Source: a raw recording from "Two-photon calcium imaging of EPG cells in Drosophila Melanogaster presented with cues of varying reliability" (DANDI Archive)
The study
The authors image EPG neurons, the head-direction (compass) cells of the Drosophila central complex, in head-fixed flies walking on an air-supported ball with visual and/or wind cues. They ask how cue reliability shapes the head-direction signal and how cues are combined and learned.

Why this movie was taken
One of many recordings, not chosen for what it shows. Adult female fly 21 (60D05/GCaMP7f) sees a bright stripe in closed loop. Gain is inverted (stripe moves the wrong way when the fly turns) until 19.8 s, ending an 800 s block, then normal. GCaMP7f brightens with calcium. The protocerebral bridge runs across the frame; each half maps the full circle of directions. Top: fluorescence, mean of 12 planes. Bottom: same view, rise above each pixel's 20th percentile in this clip; leftover brain movement also shows there. 183 frames over 59.46 s, about 0.33 s apart, each averaging 3 volumes; motion-corrected in plane, smoothed, rotated, possibly mirrored. Scale not recorded. The stripe and fly are not shown. Recorded ball heading varies between about -38 and 200 degrees until 25.5 s, then stays between 76 and 129 degrees.

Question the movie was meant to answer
Where along the bridge is EPG activity, and how do its position and strength relate to the fly's turning before and after the gain switch?

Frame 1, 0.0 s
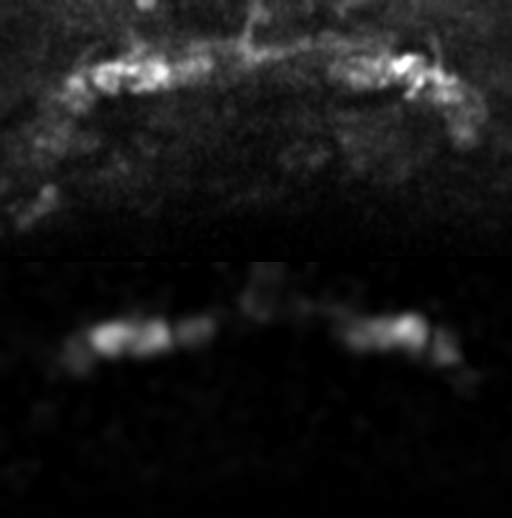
The fly's compass is active and points to one direction, which EPG axons report twice, once in each half of the protocerebral bridge. GCaMP7f calcium is high in a few neighbouring glomeruli midway along each half, fading toward the midline and toward the lateral tips. The left patch peaks over two adjacent glomeruli, and the right one peaks at its lateral side with a dimmer shoulder toward the midline.

From other work, each EPG neuron has its dendrites in one wedge of the ellipsoid body and sends its axon to one bridge glomerulus, with neighbouring wedges alternating sides, so a single bump in the ring becomes two. Local excitation and broad inhibition, partly through Delta7 neurons in the bridge, keep the bump compact. PEN neurons push it around when the fly turns, while visual ring neurons anchor it through plastic inhibitory synapses.

The experiment sets these inputs against each other. Under inverted gain, self-motion and the stripe call for opposite shifts, and the fly has lived with this for about 780 s. The compact paired bumps show that the network still holds a coherent heading estimate. One frame cannot say whether that estimate follows the stripe or the turning; its movement around the switch at 19.8 s will be informative.

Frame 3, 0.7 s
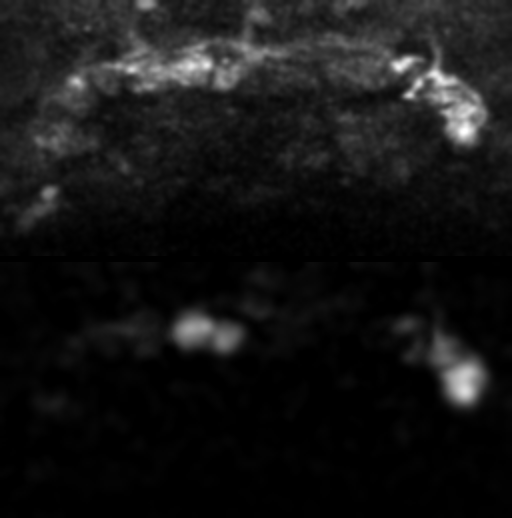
The compass has swung to a new heading. The EPG bump moves about two glomeruli in the same direction along both halves of the bridge, toward the midline on the left and to the lateral end on the right. Because each half maps the circle in the same order, this matched shift is what rotation of one bump in the ellipsoid body would produce, roughly 80–90 degrees at about 45 degrees per glomerulus.

Most of the move is over by 0.3 s; the bump then holds while calcium in the formerly active glomeruli fades. That residue probably mixes slow GCaMP7f decay with averaging across the move. The new peaks stay strong and compact, so inhibition is probably silencing the old site as the new one takes over.

A rapid turn driving PEN neurons is a likely cause, but stripe motion could also contribute. The sampling cannot separate a fast sweep through intermediate headings from a jump.

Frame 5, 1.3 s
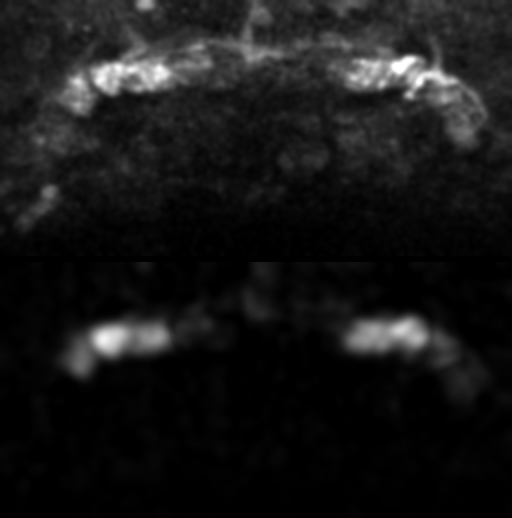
The compass swings back. The EPG bump reverses along both halves of the bridge, moving laterally on the left and toward the midline on the right by a little over two glomeruli, roughly 100 degrees in under 0.7 s. This brings it near its position at the start of the clip.

This time the bump is caught in passage. At 1.0 s each patch is dimmer and spread over about three glomeruli, and on the right a glomerulus between the old and new sites is brighter than either before or after. That favours a sweep through neighbouring EPG neurons over a jump, although averaging volumes also broadens the bump. By 1.3 s it is strong again and the right lateral tip has largely faded, as expected if inhibition silences the neurons left behind.

The reversal probably reflects a turn the opposite way, driving the PEN population of the other side. Under inverted gain the stripe could instead be pulling the bump; without the turn's direction, these cannot be separated.

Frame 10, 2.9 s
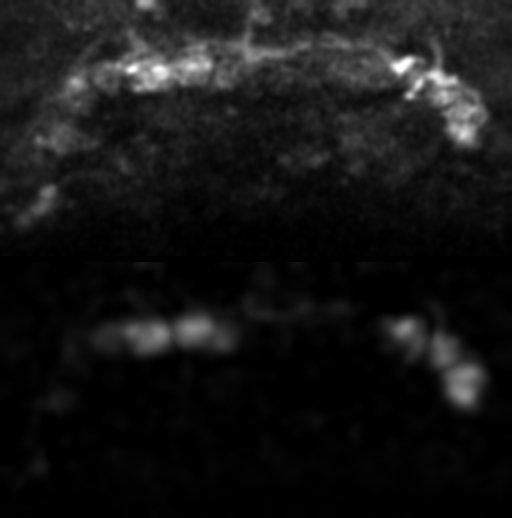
The compass turns back toward the heading it held at 0.7 s, this time in two steps separated by a hold. The EPG bump keeps its place until 1.6 s, then moves by perhaps half a glomerulus by 2.0 s, toward the midline on the left and laterally on the right. It stays there until 2.6 s, apart from a faint rise along the trailing edge of both patches at 2.3 s. By 2.9 s it has advanced about one more glomerulus and now reaches the right lateral tip, giving a total of very roughly 60–70 degrees.

The step-and-hold pattern probably reflects bursts of turning that drive PEN neurons, with recurrent excitation holding the bump in between, though the stripe could contribute.

At 2.9 s each patch is dimmer and spans about three glomeruli, as in the passage at 1.0 s, so the bump is probably still moving or was averaged mid-move. The left peak had already dimmed during the hold, so motion blur may not explain all the loss; weaker EPG drive, perhaps from slower turning, is possible.

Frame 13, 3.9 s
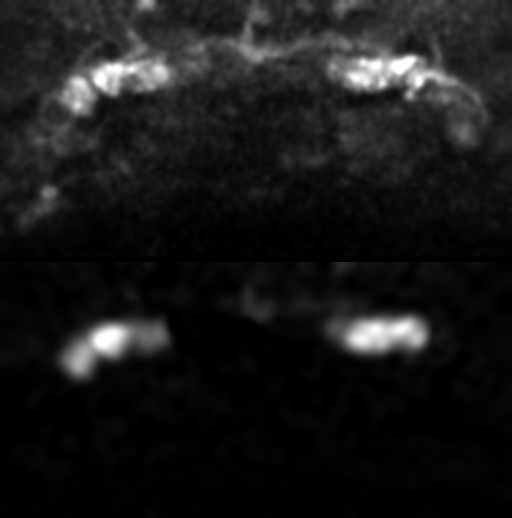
The compass reverses again, and its signal strengthens as it goes. The EPG bump slides laterally on the left and toward the midline on the right by about one and a half to two glomeruli, very roughly 70–90 degrees in a second, slower than the reversal around 1.0 s. At 3.3 s the right lateral tip is already fading while the glomeruli on the new side gain calcium. By 3.6 s the leading neurons dominate, leaving a weak tail that is gone on the right by 3.9 s. This graded handover again fits a sweep through neighbouring EPG neurons.

The fly's own turn is the likely driver, through PEN neurons. Recorded heading rises by 91 degrees between the samples at 3.0 and 4.5 s, a close match in size. In other flies of this dataset under normal gain, rising heading moves the bump this same way along the bridge, whereas the inverted stripe calls for the opposite shift.

The bump never sharpened at the heading reached at 2.9 s, and it stayed broad and dim while turning back. Calcium summed over the bridge then rises by about half, more than a loss of motion blur would give. In other work EPG activity rises with turning speed [PMC9729112], so stronger PEN drive is plausible, with inhibition clearing the tail.

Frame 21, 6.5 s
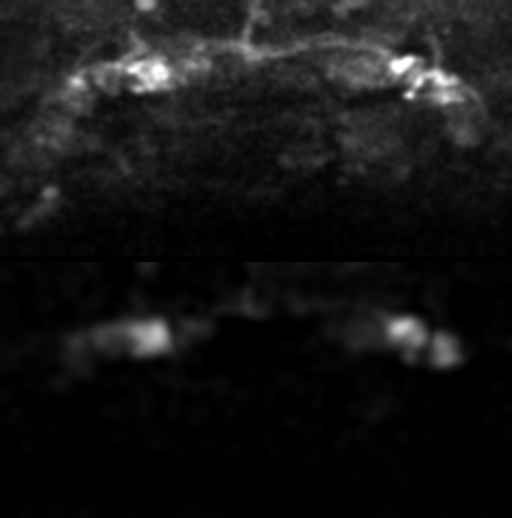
The compass holds one heading for over a second, then turns back with a weaker signal. Until 5.2 s the EPG bump stays strong and sharpens: the trailing glomerulus on the left fades, while both patches shift slightly further in the direction they had been moving. Recurrent excitation probably sustains the bump while inhibition clears its edge. Because it stays bright with so little movement, the link I drew at 3.9 s between brightness and faster turning now looks weaker; forward walking or cue input could contribute.

At 5.6 s the neurons on the opposite edge regain calcium, an early sign of reversal. By 6.2 s the peak has moved about one to one and a half glomeruli, toward the midline on the left and laterally on the right, roughly 45–70 degrees. The bump barely moves by 6.5 s yet remains dim, with a faint lateral tail on the left, so motion blur alone is unlikely.

Recorded heading falls by 88 degrees between 4.5 and 6.0 s, so the fly turned back and the compass followed in the matching direction, though not as far. The stripe, moving the wrong way, may have held the bump back. EPG drive has also dropped, and because the fly had just made a large turn, a simple lack of turning does not explain that.

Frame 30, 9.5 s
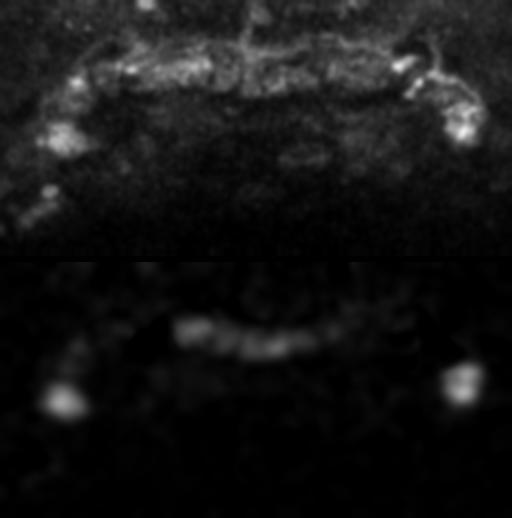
The compass reverses once more, broadens, then re-forms at headings it had not signalled so far. From 7.2 s, EPG neurons lateral on the left and toward the midline on the right gain calcium; by 7.5 s they lead, about two glomeruli on. The older glomeruli stay lit while the leading edge creeps further, reaching the next lateral glomerulus on the left by 8.5 s, so a strong but wide bump replaces a clean handover. Competing stripe and self-motion drives could cause this, as could back-and-forth turning averaged together.

By 9.1 s activity is dim and spread over most of both halves. By 9.5 s it concentrates at both lateral ends, with weaker glomeruli around the midline, while the former sites go dark. From known wiring, the lateral and medial ends of each half represent neighbouring headings, so these patches probably form one bump crossing the map's seam, not several competing bumps.

The new position is roughly 150 degrees or more from the previous one. The recorded heading falls by only 48 degrees between 7.5 and 9.0 s, so the bump probably changed its offset from the fly's heading, as a collapse and re-forming under conflicting inputs would allow. A brief fast turn between heading samples remains possible, and the route around the ring is unresolved, since at 9.1 s both flanks of the old bump are lit.

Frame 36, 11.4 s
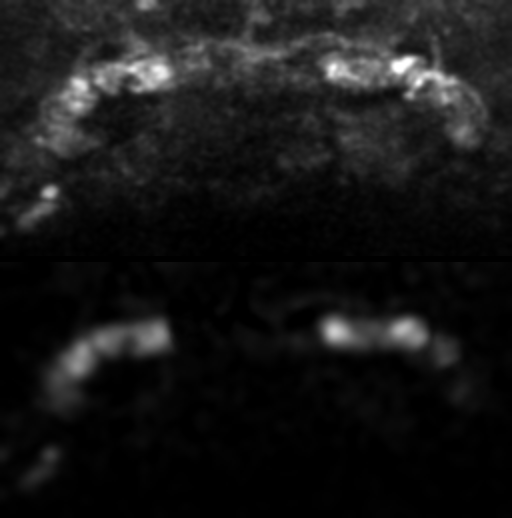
The compass holds its new heading for about a second, then leaves it for headings near the middle of the map, on roughly the opposite side. From 9.5 to 10.5 s, EPG activity stays at both lateral tips and in the weaker glomeruli around the midline. That stability supports one bump straddling the map's seam, probably sustained by recurrent excitation.

At 10.8 s the tips dim and activity spreads. A simple rotation would carry both halves in matching directions, as in the earlier swings. Instead, glomeruli light up inward from both ends of each half, most clearly on the right, where two separate peaks flank a dimmer gap at 11.1 s and still do at 11.4 s. By then the midline is dark, the tips are weak, and activity spans three or four glomeruli per half.

The bump may have partly collapsed and begun re-forming, with inhibition not yet selecting one site. Conflicting stripe and self-motion drives could do this, but a rapid turn or back-and-forth movement, blurred by averaging and slow GCaMP7f decay, remains possible.

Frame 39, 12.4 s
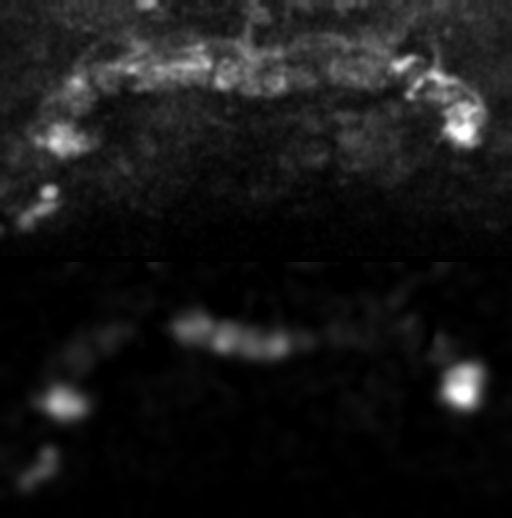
The compass briefly settles into one orderly bump, then swings quickly back to the seam heading it held from 9.5 to 10.5 s. At 11.8 s the gap on the right fills in, and EPG calcium leans to the lateral side on the left and toward the midline on the right. That matched bias suggests inhibition was favouring one site, so the twin peaks at 11.4 s may have been a moving bump smeared by averaging and calcium decay as much as a collapse.

By 12.1 s the neurons dim and activity spreads in the opposite direction, toward the midline on the left and the tip on the right. By 12.4 s both lateral tips and the midline glomeruli are active and the middle of each half is nearly dark. The bump has crossed nearly half the ring, about four glomeruli or 170–190 degrees, in 0.7 s. The intermediate stage leans toward a sweep, although by then activity is spread over most of both halves. The return of the same pattern supports a single bump crossing the map's seam.

Recorded heading differs by only 12 degrees between 10.5 and 12.0 s. Either the fly turned far and back between those samples, or the bump moved without a lasting turn, as might happen when stripe and self-motion pull it toward different sites.

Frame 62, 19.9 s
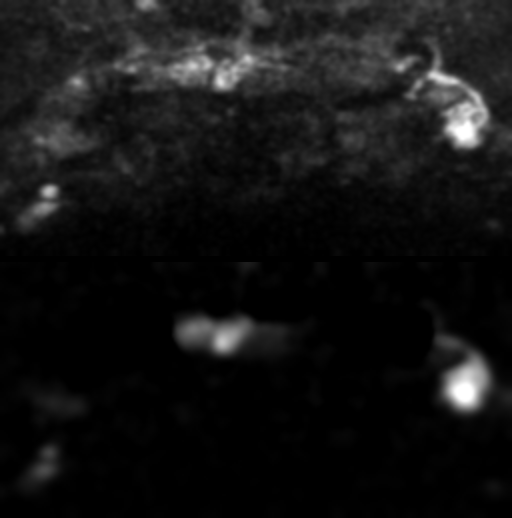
The compass stays near the map's seam for over seven seconds, ending the earlier half-ring swings. Within that region the EPG bump still shifts by up to about two glomeruli (roughly 80 degrees). By 13.7 s the left tip and the right side of the midline have strengthened as the right tip dims. Between 15.0 and 15.4 s the balance flips in a single quick step, and the bump then stays dimmer, with a nearly dark left tip, until a quick step back at about 17.3 s. This reciprocal exchange between ends further supports one bump crossing the seam.

By 18.6 s the midline patch is narrower and brighter and the right tip strong, so the network probably selects its heading more sharply. At 19.9 s the midline activity has slid mostly into the left half, and the right patch extends medially.

The fly's turning probably drives these shifts. Recorded heading falls from 14 to -38 degrees between 16.5 and 18.0 s, then rises to 52 by 19.5 s, and the bump goes one way and then back in the same sense as the turn at 3.9 s, though by only about 30–40 degrees. The opposing stripe may be damping the shift. The gain switch at 19.8 s coincides with the last frame, so the latest shift cannot yet be credited to it.

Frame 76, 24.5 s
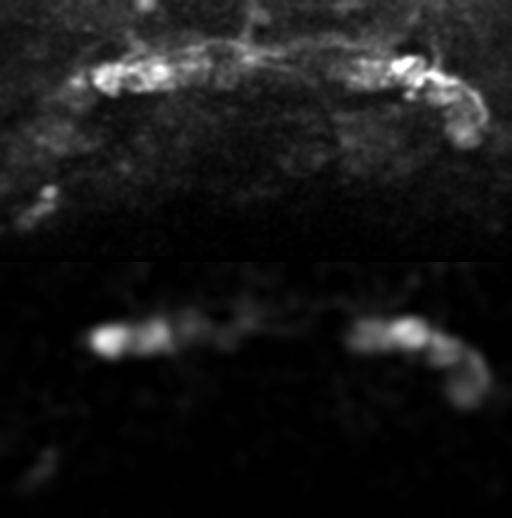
The compass holds its seam heading for about four seconds after gain returns to normal, then makes another large swing. The EPG bump briefly leans less than a glomerulus laterally on the left and toward the midline on the right at 20.6 s, but is back by 21.6 s. By 22.9 s activity is confined mainly to one glomerulus per half, so inhibition is probably trimming the flanks while recurrent excitation sustains the peak; on the left a neighbour has regained calcium by 23.8 s.

By 24.5 s the bump has moved about two to three glomeruli laterally on the left and about two toward the midline on the right, roughly 90–120 degrees in 0.7 s. Dimmer neurons trail back to the right tip, suggesting a sweep whose calcium is still decaying.

The gain switch causes no immediate jump or collapse. A turn probably drove the swing through PEN neurons, now with stripe motion in agreement, although stripe synapses shaped under inverted gain may not yet have readjusted.

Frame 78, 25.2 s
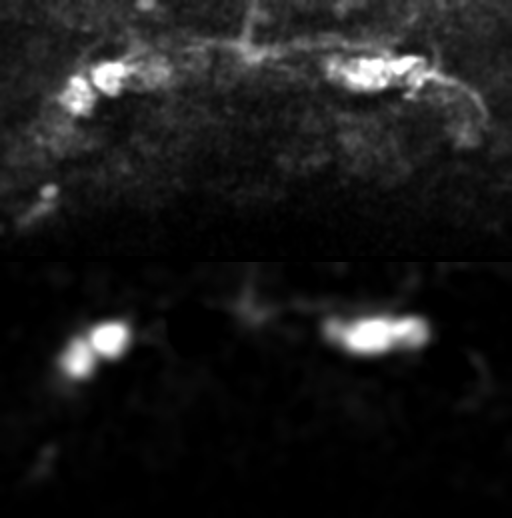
The compass finishes its swing, slowing and strengthening as it nears a new heading. The EPG bump moves on in the same direction by roughly one glomerulus (about 45 degrees), laterally on the left and toward the midline on the right, which is about half the pace of the preceding 0.7 s. By 24.8 s the trail to the right tip has almost gone, so it was probably decaying calcium and averaging across the move, as a sweep would leave. By 25.2 s two neighbouring glomeruli dominate on the left, and on the right one peak has a weaker glomerulus on each side.

GCaMP7f rises well above its level during the swing while the abandoned neurons go dark, so recurrent excitation and inhibition are probably concentrating activity at the new site. Less motion blur explains some of this. Stripe and self-motion now agreeing could add drive, but strong bumps also occurred under inverted gain, so this single case cannot show it.

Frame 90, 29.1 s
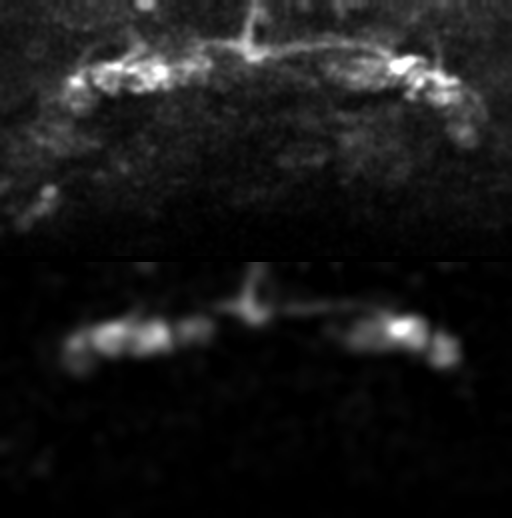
The compass holds one heading for about three seconds, then starts to swing back with a weaker, wider signal. Through 28.4 s EPG calcium stays mostly in the same two neighbouring glomeruli on the left and the matching patch on the right. The hold is broken once, at 27.4 s, when the bump leans by about 30 degrees toward the midline on the left and laterally on the right; it is nearly back by 27.8 s. Recurrent excitation and inhibition probably keep the bump in place.

By 29.1 s it has moved roughly one glomerulus (about 45 degrees) in that same direction, and dim activity spans about four glomeruli on the left and three on the right. Averaging across a turn probably explains part of this, as in earlier passages, though weaker drive is possible.

The hold is not simply a fly standing still. Recorded heading falls from 200 degrees at 25.5 s to 129 at 27.0 s while the bump shifts by only about 10 degrees, and stays near 120 afterwards. Either the heading sampled at 25.5 s was a brief overshoot that the bump did not follow, or the bump's offset from heading changed just after the large swing. The bump is also bright whether heading changes quickly or little, which further weakens the link I drew between brightness and turning speed.

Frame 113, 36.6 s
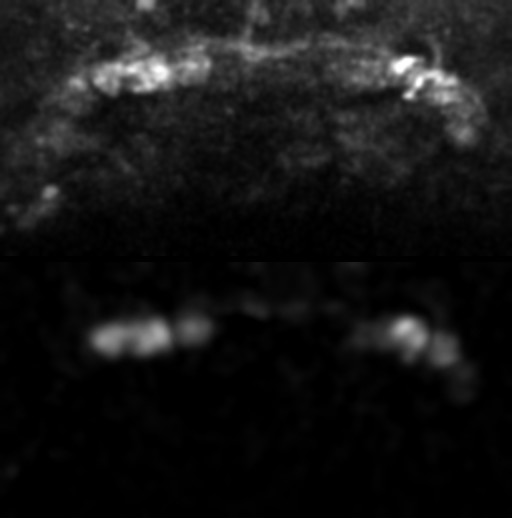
The compass stays within a narrow range of headings, rocking slowly back and forth by about one to one and a half glomeruli (roughly 45–70 degrees). The swing I saw beginning at 29.1 s did not continue: by 30.4 s EPG calcium is back laterally on the left and toward the midline on the right, in a stronger, narrower bump. It then moves the opposite way, reaching the right lateral tip by 32.7 s, recovers much of that distance by 35.3 s and eases back slightly by 36.6 s.

The matched shifts in both halves fit small alternating turns acting through PEN neurons. Recorded heading falls by about 40 degrees between 30.0 and 33.0 s and recovers half of that by 36.0 s, the direction and roughly the size of the bump's movement. Stripe and self-motion now agree, which may help stability.

The bump is brightest at 30.4 and 35.3 s, near the same heading, and dimmer further along. Heading-dependent visual drive or uneven GCaMP7f expression could explain this, as could walking. Depth drift is unlikely, because the dim tissue below the bridge keeps a constant brightness; the fading midline stalk probably carries calcium of its own.

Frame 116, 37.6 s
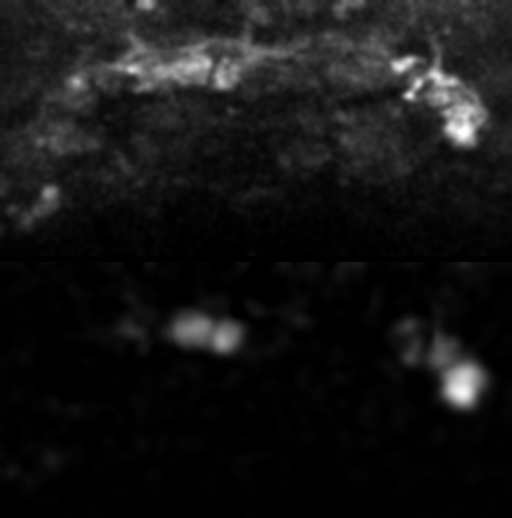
The compass swings again within its narrow range, in two quick steps with a pause between them. By 36.9 s EPG calcium has risen in the next glomerulus toward the midline on the left and at the lateral tip on the right. The bump then barely changes until 37.2 s, and by 37.6 s it has advanced again. The total is about one and a half to two glomeruli (roughly 70–90 degrees), somewhat more than the 53-degree range of ball heading, although glomerular spacing gives only a coarse angle.

Two bursts of turning, acting through PEN neurons, probably drive the steps, with the stripe now in agreement. The spread across three right glomeruli during the pause fits a handover, and inhibition has probably begun clearing the older sites by 37.6 s.

The right tip is now brighter than the peak it replaced, but the left patch is slightly dimmer and calcium summed over the bridge falls by about a tenth. The bright tip therefore reflects activity packed into fewer neurons, not a stronger compass signal, and a weaker total at this end of the range, from heading-dependent drive or uneven GCaMP7f expression, remains possible.

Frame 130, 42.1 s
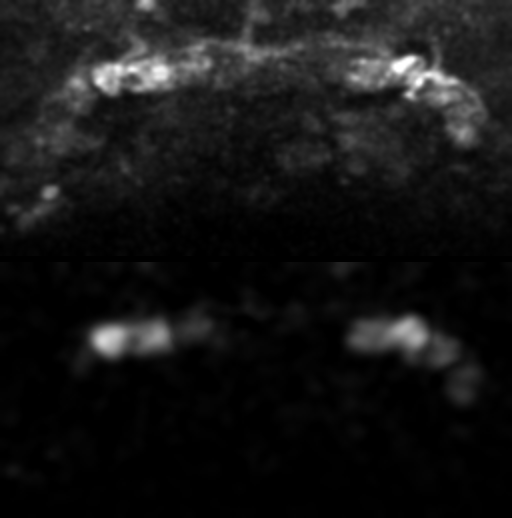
The compass leaves the heading it reached at 37.6 s and rocks back and forth with a weaker, wider bump, then makes a larger step. By 39.2 s EPG calcium has slid laterally on the left and toward the midline on the right. It partly returns by 39.9 s, repeats the shift by 40.5 s and returns again by 41.5 s, each time by half to one glomerulus (roughly 20–45 degrees). Matched movement in both halves fits small alternating turns, probably acting through PEN neurons.

Activity spans about three glomeruli per half throughout, perhaps because rocking blurs with GCaMP7f decay, or because weaker drive leaves inhibition unable to sharpen the peak.

By 42.1 s the bump has moved about one further glomerulus and strengthened on the left, while dim calcium trails to the right tip, as after a sweep. The net shift, about two glomeruli or 90 degrees, again exceeds the 53-degree heading range, so bump and turning may not match one-to-one, though this angular estimate is coarse.

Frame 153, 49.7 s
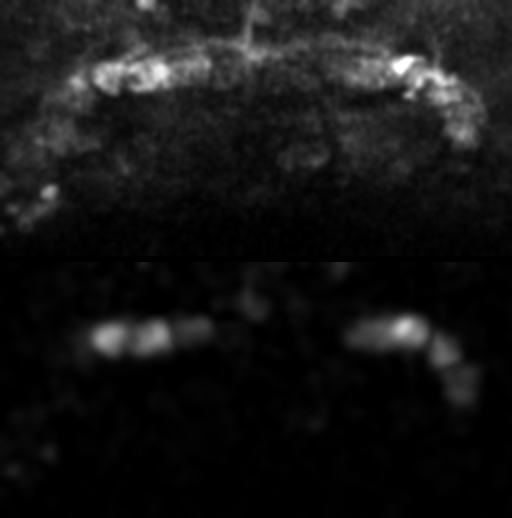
The compass starts to swing to and fro, and each swing alternates between a sharp bump and a broad one. By 42.8 s the EPG bump is compact, lateral on the left and toward the midline on the right. By 44.1 s it has spread back to the right lateral tip. By 44.8 s it is sharp again, with the glomeruli left behind nearly dark, so inhibition is probably clearing them while recurrent excitation sustains the peak.

The cycle then repeats. The bump is broad and shifted by about one and a half glomeruli (roughly 70 degrees) at 45.7 s, sharp at 47.4 s, broad and shifted again at 48.0 s, sharp at 49.0 s, and on its way back by 49.7 s. Each round trip takes about two seconds. The broad states look dim because calcium is shared among more neurons: the total over the bridge changes far less than the local peak, which halves. The network is therefore probably spreading its activity more than losing drive.

Alternating left and right turns acting through PEN neurons, smeared by averaging, could cause this. Recorded heading stays between 118 and 107 degrees from 45.0 to 49.5 s, but samples 1.5 s apart could miss such brief turns. If the fly is turning little, the bump would instead be wavering around one heading, perhaps because its inputs do not yet agree.

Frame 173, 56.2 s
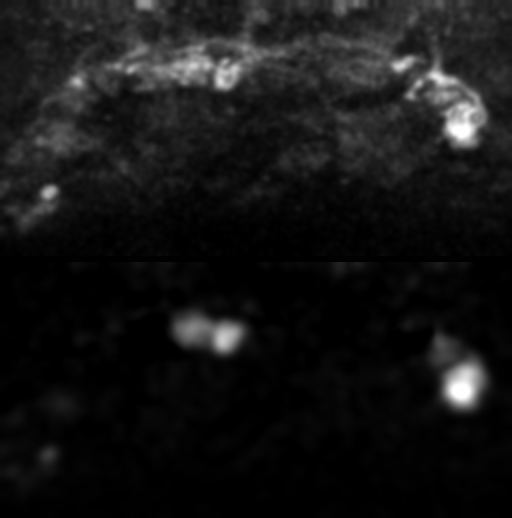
The compass keeps swinging to and fro about every two seconds, then makes a larger move to the other edge of its range. The EPG bump spreads toward the midline on the left and the right lateral tip by 50.6 s, returns by 51.0 s, and by 52.6 s spreads further, becoming the dimmest and among the widest of this stretch, with some calcium at the left lateral end as well. By 53.3 s it is sharp again and back on the lateral side of the left half, a return of roughly 95 degrees in under a second. It spreads once more at 54.2 s and is compact by 54.9–55.2 s, probably because inhibition clears the flank.

By 56.2 s the bump has moved about two to two and a half glomeruli (roughly 90–110 degrees) within a second, leaving the old sites dark. Recorded heading falls by 32 degrees between 54.0 and 55.5 s, the right direction for this move but much less than its size. The bump may therefore be turning more than the fly, its offset from heading may be changing, perhaps as stripe synapses readjust, or a fast turn fell between samples.

The right tip is bright, but the left patch is weaker than before and calcium summed over the bridge is slightly lower, so the new site holds a compact bump and not a stronger one.

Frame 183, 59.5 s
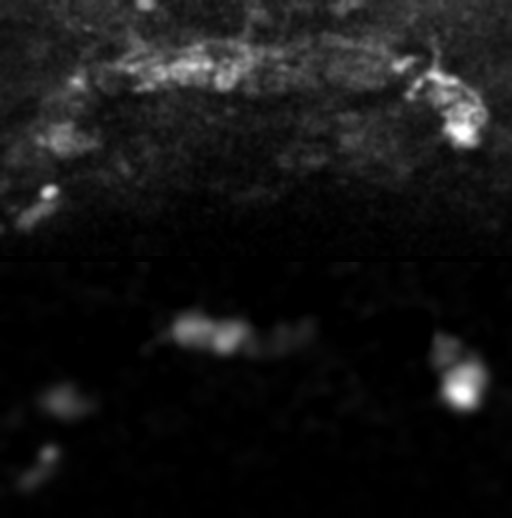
The compass stays at the edge of its recent range for the last three seconds, rocking by about half to one glomerulus (roughly 20–50 degrees). The EPG bump leans laterally on the left and toward the midline on the right by 57.2 s, returns and slightly overshoots by 57.8 s, repeats the lean at 58.8 s and is back by 59.5 s. Small alternating turns acting through PEN neurons probably drive this; recorded heading is 95 and 97 degrees at 57.0 and 58.5 s.

At 57.8 s, calcium also rises at the left lateral end and beside the midline, as expected if the bump's flank reaches the map's seam. The left end stays active during the opposite leans, so the bump has probably widened, with weaker inhibition or slow GCaMP7f decay. A small spot beyond that end brightens too. It was also bright when the bump last sat at the seam, and the brain hardly shifts, so it is probably part of the EPG population.

At nearly the same recorded heading at 36.0 s, the bump lay about 70 degrees away, so its offset from the fly's heading has changed since then. Across the clip, the gain switch brought no immediate reset. Heading varied less later, yet the bump still covered about half the ring, which argues against a stripe anchor that had already become firm.

